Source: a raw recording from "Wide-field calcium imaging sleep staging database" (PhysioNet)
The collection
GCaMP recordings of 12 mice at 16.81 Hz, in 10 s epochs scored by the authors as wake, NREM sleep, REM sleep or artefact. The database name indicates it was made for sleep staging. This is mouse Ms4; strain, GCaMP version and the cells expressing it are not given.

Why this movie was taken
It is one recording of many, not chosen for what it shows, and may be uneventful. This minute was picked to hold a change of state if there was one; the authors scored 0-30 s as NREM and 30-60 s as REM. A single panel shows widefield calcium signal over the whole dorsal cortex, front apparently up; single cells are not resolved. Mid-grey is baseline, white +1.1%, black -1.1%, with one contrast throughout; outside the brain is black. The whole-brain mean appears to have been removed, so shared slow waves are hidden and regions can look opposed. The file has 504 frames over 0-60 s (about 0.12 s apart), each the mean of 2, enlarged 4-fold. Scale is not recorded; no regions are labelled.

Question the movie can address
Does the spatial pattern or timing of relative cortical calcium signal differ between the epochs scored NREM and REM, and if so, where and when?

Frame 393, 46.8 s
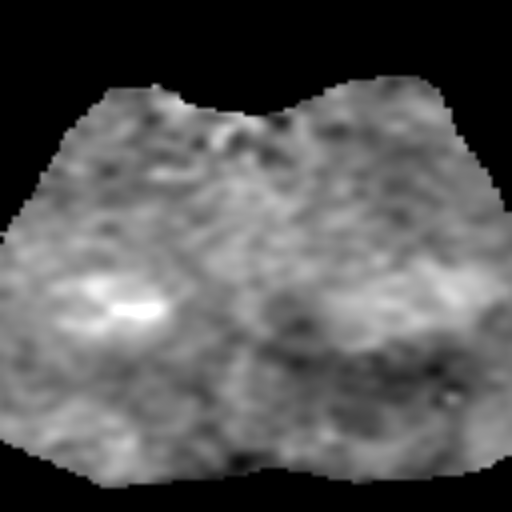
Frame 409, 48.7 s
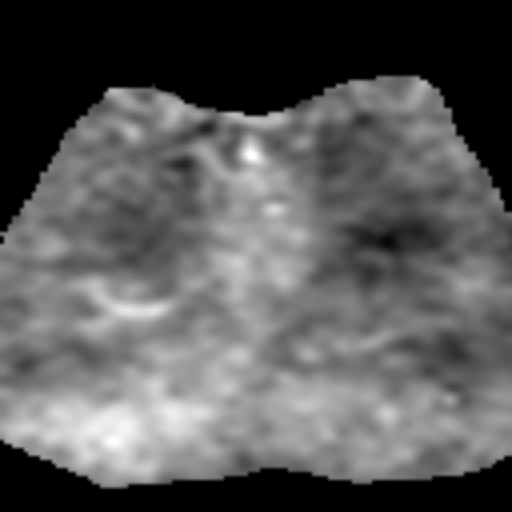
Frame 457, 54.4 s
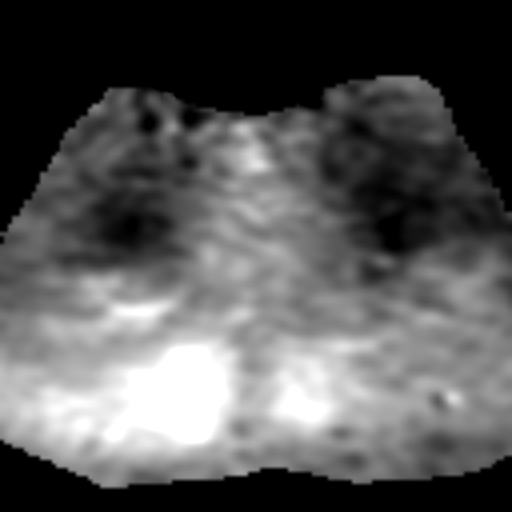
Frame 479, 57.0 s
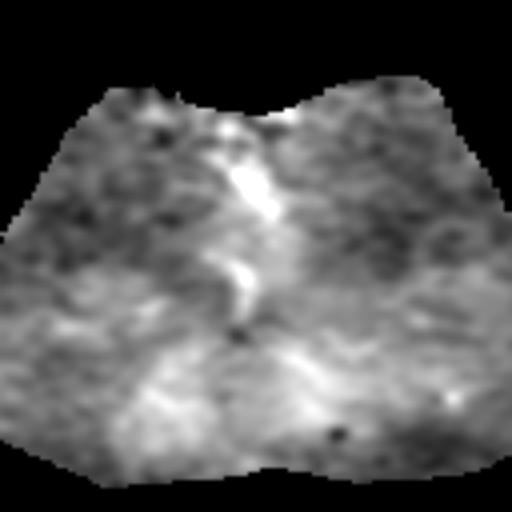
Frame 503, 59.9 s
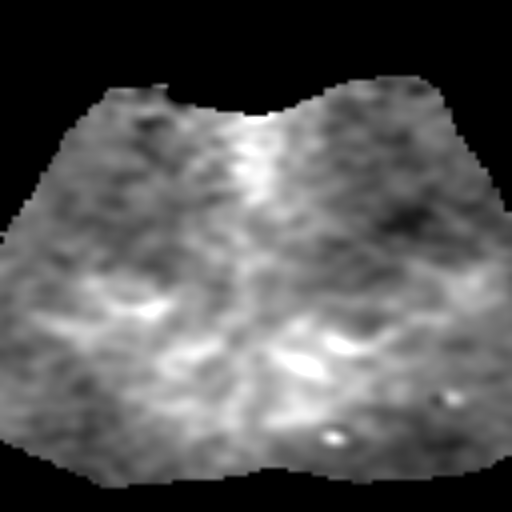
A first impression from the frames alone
Posterior REM activity migrates over seconds, from left lateral toward medial and then forward. Seen: at 48.7 s the posterior excess is centred in left lateral hindmost cortex. By 49.5 to 51.3 s its strongest part lies more medially and the right side has joined. At 54.4 s it is medial on both sides. By 57.0 s left lateral hindmost cortex is below baseline, and at 58.1 to 59.9 s the excess lies further forward. Known: NREM slow waves cross cortex in well under a second, so a drift over about 10 s is not such a wave. Inference: REM drive may pass slowly between posterior networks, from visual toward retrosplenial and parietal areas. A spreading blood-volume response or slow displacement of the tissue could also move the peak.

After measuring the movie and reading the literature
Posterior REM signal reshapes; no ordered travel shown
In one sleeping mouse a bright band at the back of the cortex changes shape over about ten seconds of REM sleep, but its sides and middle switch on nearly together, the order differs in other REM bouts, and the later shift comes with a blood-vessel-like pattern, so travel between brain areas is not shown.

The decisive tests cannot be run: no reflectance channel, raw images or data before mean removal are available. The cause of the slow change is therefore untested, and 'artefact' is my best category rather than a demonstration.

What is seen, in one REM bout of mouse Ms4, is a bright hindmost band that appears at about 48.5 s and changes shape over ten seconds. Medial cortex gains relative to lateral cortex on both sides, and the left centre ends about 15 of 128 pixels further forward.

An ordered passage is not seen. Medial and lateral cortex on both sides reach half of the main rise in the same 0.24 s interval. Left lateral cortex began brighter, part of the right had risen earlier, and left lateral cortex reached its maximum at 54.6 s, after it should have been left behind. Across six REM bouts, lateral cortex led on both sides at the largest rise in two, medial led in one, two were simultaneous, and one was simultaneous on its only measurable side. The whole three-step sequence was found in none of the five other movies. I withdraw one argument: a single spatial mode dominating does not exclude travel, because a simulated travelling peak gives the same result.

The last stage has fine vessel-like structure and fixed point features of changing contrast. It resembles the same animal's steady REM pattern in another recording, which fades after awakening. Subtracting any of four such patterns, scaled only from fine structure, leaves nearly the same left medial-lateral balance at 49-52 and 57-60 s, with a dip at the 54.5 s burst; a mirrored control does not remove the shift. Against my reading, part of the right and parietal drift remains, and these patterns also contain neural signal.

Processing could have contributed. Removing the whole-brain mean makes fading in one place look like brightness elsewhere and forbids reading 'below baseline' as suppression. Frame averaging cannot create a ten-second drift but hides lags below about 0.24 s. The excerpt ends at 60 s, so the later course is unseen.

The record does not mention this. Posterior REM activation, with spread often starting in retrosplenial cortex, is published (PMC9653484), as is a slow REM blood-volume change from retrosplenial to anterior cortex (PMC13408869). What might be new, a lateral-first order, is weak and inconsistent.

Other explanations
(1) Two or more neural events with different fixed layouts plus fading, no propagation and little vascular input, about 20%. For: two bursts, no lag at the main step. Against: late fine vessel-like structure.
(2) Neural drive passing slowly from visual to retrosplenial/parietal cortex, about 8%. For: lateral lead on both sides at the largest rise in 2 of 5 other movies; residual right and parietal drift. Against: zero lag in this movie, opposite order in Ms1_fc7, second lateral burst, full sequence in 0 of 5. Spatial-mode analysis cannot decide this.
(3) Mainly tissue displacement or focus drift, about 12%. For: fixed point features of opposite sign. Against: the two broad fast bursts are hard to get this way (inference); raw images are needed.
Mean removal contributes to any of these: each frame sums to near zero, so 'below baseline' is not suppression.

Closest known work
PMC9653484 (opened, passages) is nearest: cortex-wide calcium imaging in mice, posterior dominance in REM, motor cortex suppressed, global signal removed; the REM component 'often occurred as a spreading activation pattern starting from the RSP' (Fig. 4c, Supplementary Fig. 13, Movies 4-5; not seen). Same: posterior REM activation and spread. Differs: retrosplenial start rather than lateral visual; component events of about 0.9 s.
PMC13408869 (opened, passages): REM blood-volume rise starts in retrosplenial cortex and reaches anterior cortex about 15 s later. Same: slow posterior-to-anterior change. Differs: blood volume, read as a fluorescence fall, usually left hemisphere only.
PMC7758068 (opened, passages): large sleep blood-volume increases in somatosensory cortex.
PMC6299136 (opened, passages): rat REM vascular surges, strong in retrosplenial cortex.
PMC12119086 (opened, passages): haemodynamic changes in GFP fluorescence comparable to sensor signals.
Left as new: at most a lateral-first order in some bouts, which is inconsistent across the six bouts examined.

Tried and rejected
Same onset rule on the two largest rises in each of 6 REM bouts: left lags measurable in 11 of 12 events (lateral first 4, together 4, medial first 3); right in 9 of 12 (3, 3, 3). In the main movie's second-ranked rise, at 37.6 s, medial leads by 0.23-0.24 s on both sides. Small events are noisy; one right lag is -2.14 s. The rule does find lags near 1 s, so it can detect an order.
Spatial modes: failed their positive control and are withdrawn.
Centroid tracking: shows net shift but cannot separate movement from re-weighting.
Right lateral-medial lag of 1.43 s over all REM: r=0.46 only, not trusted.
Not runnable: haemoglobin-corrected data without mean removal, atlas alignment, raw-image displacement, eye movements or EEG. A check's printout was cut off and rerun in a check.

